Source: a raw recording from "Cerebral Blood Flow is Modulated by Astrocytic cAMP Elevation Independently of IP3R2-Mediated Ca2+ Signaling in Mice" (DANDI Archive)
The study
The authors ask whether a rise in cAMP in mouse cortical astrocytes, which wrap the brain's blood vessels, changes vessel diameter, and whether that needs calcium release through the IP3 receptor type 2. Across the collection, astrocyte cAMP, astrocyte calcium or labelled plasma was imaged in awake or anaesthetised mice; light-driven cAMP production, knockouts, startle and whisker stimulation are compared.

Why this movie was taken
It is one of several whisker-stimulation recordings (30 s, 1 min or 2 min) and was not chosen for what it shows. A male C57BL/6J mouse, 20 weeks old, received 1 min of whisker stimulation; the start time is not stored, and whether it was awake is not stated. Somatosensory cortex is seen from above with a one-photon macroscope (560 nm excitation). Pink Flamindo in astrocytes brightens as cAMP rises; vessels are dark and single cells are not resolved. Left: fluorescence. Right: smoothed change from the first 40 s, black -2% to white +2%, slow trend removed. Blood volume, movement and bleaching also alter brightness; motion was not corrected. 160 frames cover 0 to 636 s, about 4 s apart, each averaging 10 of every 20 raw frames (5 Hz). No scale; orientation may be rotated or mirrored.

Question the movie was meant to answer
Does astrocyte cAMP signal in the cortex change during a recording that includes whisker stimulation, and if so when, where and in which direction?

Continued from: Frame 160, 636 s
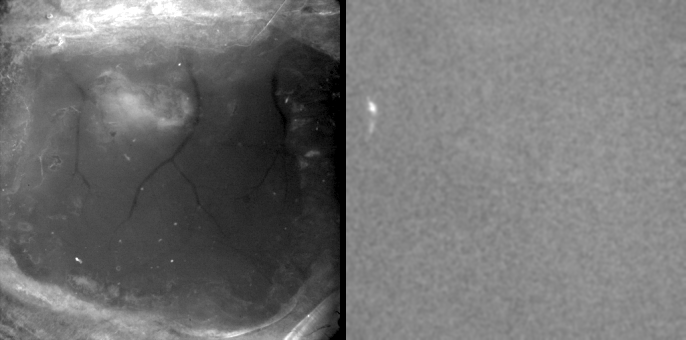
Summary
Astrocytes link neuronal activity to the cortical blood supply: in other work, transmitters such as noradrenaline raise their cAMP through Gs-coupled receptors and phosphodiesterases clear it. In this movie blood gives the clear response and no cAMP change is established. From 68 to 72 s the central vessel and its neighbours lighten by 0.1 to 0.17%, while a cortical region below the brightly fluorescing patch dims to about 0.2% below the opposite side. The vessel lightening fades by about 104 s; the dimming lasts until about 124 s and is largely gone by 140 s. The vessels then darken by about 0.1% from 124 to 168 s.

This sequence fits whisker-evoked hyperaemia: more blood in small vessels absorbs the sensor's light, draining veins first carry more oxygen, and afterwards less. Movement in the image plane is too small to explain it. Later broad steps, for example at 152, 172, 356 and 548 s, include the non-astrocytic rim and are probably light or detector fluctuation. A sharp arc at the lateral margin reverses sign without spreading, which suits an edge or fluid better than astrocytes.

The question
The movie answers this partly. The sensor's signal does change with the stimulus, in a cortical region and downward, but blood absorption probably causes this rather than a fall in cAMP, because nearby vessels change at the same moment. The stimulus time is not stored; onset near 60 s and end near 120 s are inferred from the one-minute dimming. Other whisker recordings in this collection show a vascular response starting at the same time; its end comes earlier with 30 s and, in this mouse, later with 2 min of stimulation.

No cAMP rise is visible. Averaged over a minute, cortex does not exceed the rim by 0.1%. The brief lift at 68 s is larger in cortex than rim but too fast and short to read as cAMP. A smaller or briefer rise, or one hidden by extra blood in the active region, is not excluded. One animal and one recording cannot settle the matter.

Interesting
1. The veins darken for about 45 s after the stimulus. Flow may fall before oxygen use does, or the vessels may widen slightly. I am confident of the optical change, not of its cause. Two-wavelength reflectance and labelled plasma, with logged stimulus times, would separate these.

2. The central vessel lightens again by about 0.07% at 320 to 328 s, with faint dimming of the bright patch. This could be a spontaneous hyperaemia with arousal or movement. Confidence is moderate for the event, low for the cause. Pupil and motion recording would test it.

3. Tissue in the bright patch dims by about 0.1% from about 440 to 528 s, as it did during the stimulus. Local blood, a small cAMP fall or a focus shift could explain it. Confidence is low. A cAMP-insensitive fluorophore and a blood-volume measurement would help.

